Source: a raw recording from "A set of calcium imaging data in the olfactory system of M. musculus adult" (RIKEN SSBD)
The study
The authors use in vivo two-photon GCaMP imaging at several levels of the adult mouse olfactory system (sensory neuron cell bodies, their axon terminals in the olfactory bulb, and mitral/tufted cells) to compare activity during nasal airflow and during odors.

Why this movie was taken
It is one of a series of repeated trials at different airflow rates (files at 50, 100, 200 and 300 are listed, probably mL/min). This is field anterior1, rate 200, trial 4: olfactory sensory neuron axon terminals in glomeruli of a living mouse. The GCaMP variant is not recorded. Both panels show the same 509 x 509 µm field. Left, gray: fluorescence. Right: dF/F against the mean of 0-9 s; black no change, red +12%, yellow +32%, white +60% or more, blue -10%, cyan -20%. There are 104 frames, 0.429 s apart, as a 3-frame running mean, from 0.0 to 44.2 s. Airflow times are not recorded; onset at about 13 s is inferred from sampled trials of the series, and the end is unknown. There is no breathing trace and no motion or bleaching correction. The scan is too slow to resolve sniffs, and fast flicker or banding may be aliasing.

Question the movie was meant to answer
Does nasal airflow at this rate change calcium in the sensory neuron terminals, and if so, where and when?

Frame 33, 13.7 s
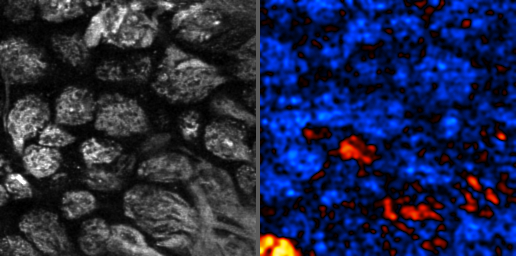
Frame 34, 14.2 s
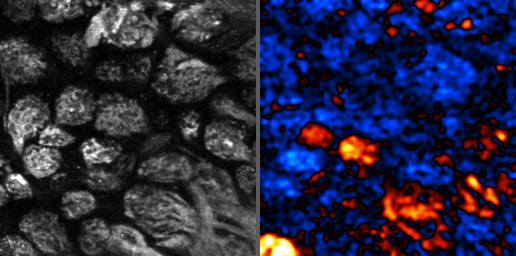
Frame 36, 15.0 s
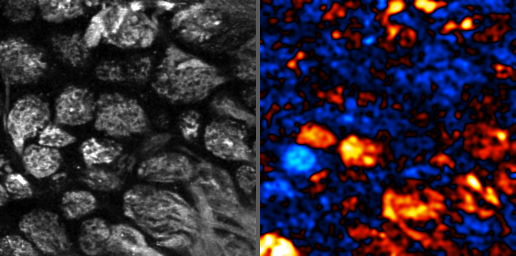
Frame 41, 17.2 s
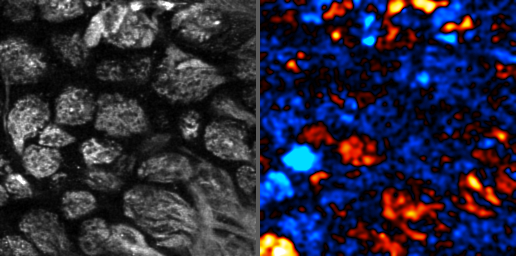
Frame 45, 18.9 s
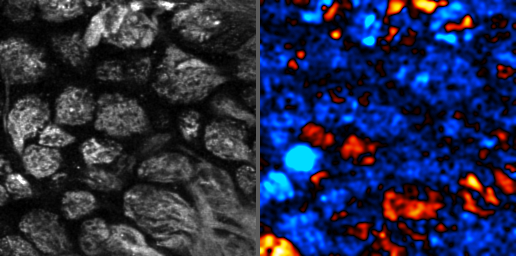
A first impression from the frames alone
Airflow-timed calcium loss that recovers far more slowly than excitation ends. Seen: the glomerulus darkens within its own outline from about 13.7-14.2 s, passes the map floor, starts to lift only after about 24 s and still sits near -11% at 44.2 s, with only a few percent shared by the field. Excited neighbours clear within about 2 s. Known: these neurons can fire spontaneously, so there is resting calcium to lose. Inference: background or breathing-driven firing in one receptor channel is suppressed, perhaps by an odorant in the air acting as an antagonist, or by prolonged presynaptic inhibition. Most work on airflow stresses excitation, so a strong suppressive channel deserves its own analysis.

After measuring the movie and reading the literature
Airflow dims one smell-input glomerulus, which recovers slowly
When air flows through a mouse's nose, one bright input site of its smell centre loses about a fifth to a third of its calcium signal in all six trials examined, and at the two higher airflow rates it returns a few seconds later than most of the sites that were excited; the cause was not tested.

Each glomerulus collects axons of sensory neurons that share one odorant receptor. No test of cause is possible with these movies, so what follows is a solid observation with an open mechanism.

In this field airflow excites several glomeruli, but one round, bright glomerulus dims in 6 of 6 trials at four rates. In the main movie it falls 30% and is still 15% down at the end; 6-7% is shared by the field. Its core, outlined only from the other movies, is 31% below the field in flow and 11% below late. It is the deepest of 50 regions in four movies and second in two. The left-edge neighbour falls in all six; the larger glomerulus below falls in five of six in raw signal. All trials are one field.

Ordinary artefacts do not give this. Shifts are at most 0.2 pixel. The core's bright-axon pattern is unchanged (r 0.97-0.99) while it dims by 19-35%, and the loss ends at a sharp border. Running averaging blurs only about 0.4 s.

Recovery is slow, but the first reader's contrast was too strong. The core reaches half-recovery at 26.2-27.0 s at rates 200-300, later than most excited regions in 4 of 4 movies; 28 of 35 excited region-trials are halfway down by 24.9 s. Some excited regions are slow too, one until 30-35 s. At rate 100 the core is in the middle of the excited range.

Evidence on mechanism cuts both ways. At rate 50 most excitation ends within seconds, yet the core stays 19% below the field, which disfavours simple inhibition by visible neighbours. Against that, suppression ranks with total sustained excitation across rates, some weak excitation remains at rate 50, and the dip passes threshold one or two frames after excitation in 6 of 6. I put loss of tonic input in the nose at about 55% (airflow, inhibitory ligand or odour washout, not separable) and bulbar presynaptic inhibition at about 30%.

Inhibitory responses of sensory terminals to odours are known (PMC7335155), and glomeruli have basal activity to lose (PMC13116878). An earlier paper argued that inhibited glomerular signals were not presynaptic (PMC3578271). What is left as new is an airflow-suppressed terminal with slow return. The probable source, Iwata 2017, and Inagaki 2020 could not be read, and this trial may already be plotted in Fig 1D. Imaging somata, filtered air, receptor blockers and a red label would decide.

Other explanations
1) Presynaptic inhibition in the bulb (GABA-B/D2), about 30%, raised after a check. For: one-to-two-frame lag in 6 of 6; depth ranks with total excitation; seconds-long recovery. Against: persists at rate 50 when excitation is mostly over; nearest excited neighbour is not suppressed; PMC7335155 cites evidence that GABA-B reduction is largely intraglomerular. Sources outside the view are not excluded.
2) Odour washout by flow, about 20% (inside the peripheral 55%). For: G is second brightest of 50 at rest; slow return fits re-accumulation. Against: brightness does not predict suppression across ROIs (Spearman 0.03, p=0.82); in PMC13116878 clean air did not change basal ratios significantly. Untested here.
3) Odorant antagonist or inverse agonist in the air, about 15% (inside 55%). Needs a contaminant; untested.
4) Direct airflow effect, such as loss of breathing-driven firing or mechanical adaptation, about 20% (inside 55%). Raw core depth is larger at higher rates (-19% at 50 and 100, -25 to -35% at 200, -34.5% at 300), but only one movie each at 50, 100 and 300.
5) Axial motion, haemodynamics or bleaching, under 5% for the dip: core pixel pattern r 0.97-0.99, no dark shadow outside the border, reversal. Drift or bleaching may make part of the late few percent.
6) pH or other indicator effect, about 5%; no calcium-insensitive label.
Remaining about 5% unknown.

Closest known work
Nearest opened: PMC7335155 (passages): odour responses in sensory axon terminals and somata; says inhibitory responses are more easily detected in glomeruli than in cell bodies. Same: negative calcium responses in terminals. Left as new: an airflow trial, one identified glomerulus over 6 of 6 trials at four rates, and the slow return; none of these was in the passages read.
PMC13116878 (passages): glomeruli have stable basal calcium partly driven by airflow and sensory neuron spiking; cites airflow responses in about 50% of glomeruli (Carey 2009, Iwata 2017). Same: a tonic level to lose. Different: nostril plugging and slow application.
PMC3578271 (passages): inhibited glomeruli under odour, argued postsynaptic because never seen in receptor axon recordings cited there. Different compartment.
PMC8059884 (passages): odour-driven decreases in glomerular glutamate. Different signal and stimulus.
PMC6597857 (passages): clean-air inhalation suppresses some tufted and mitral cells. Same stimulus class, different cells.
PMC4826873 (passages): odorants inhibit receptor neurons through PI3K; dissociated cells and epithelium.
Not opened: Inagaki et al. 2020 Cell Rep, known by title in reference lists; Iwata et al. 2017.

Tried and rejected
Lateral motion: at most 0.2 px. Field drift as cause: present (-6%), but G remains deepest after correction. Bright glomeruli simply dimming more: Spearman 0.03. Axial shift: whole-outline pixel correlation fell to 0.83-0.92 at 200-300, traced to a sharply bounded core beside a less changed rim; within the core r is 0.97-0.99. The rim may be another axon type (inference).
'All excited glomeruli clear fast': rejected in a check. At rates 200-300, 28 of 35 excited ROI-trials reach half-decay by 24.9 s; the exceptions include the top ROI (25.7-26.2 s) and the right-edge ROI (30-35 s in three movies). Exponential fits of two excited neighbours hit the bound in some movies, so a check uses half times.
Late deficit special to this trial: rejected; core is 4-11% below field late in 6 of 6.
Processing of raw data: the 3-frame mean blurs about 0.4 s either side, too little to make a 2-5 s recovery, but it limits the latency result. The reader's saturating dF/F map was not used. Gray values are 8-bit, smoothed, contrast-fixed, detector offset unknown, so percentages are approximate. One plane; the mean over an outline mixes core and rim.
Ten searches used; PMC7444332 not open.

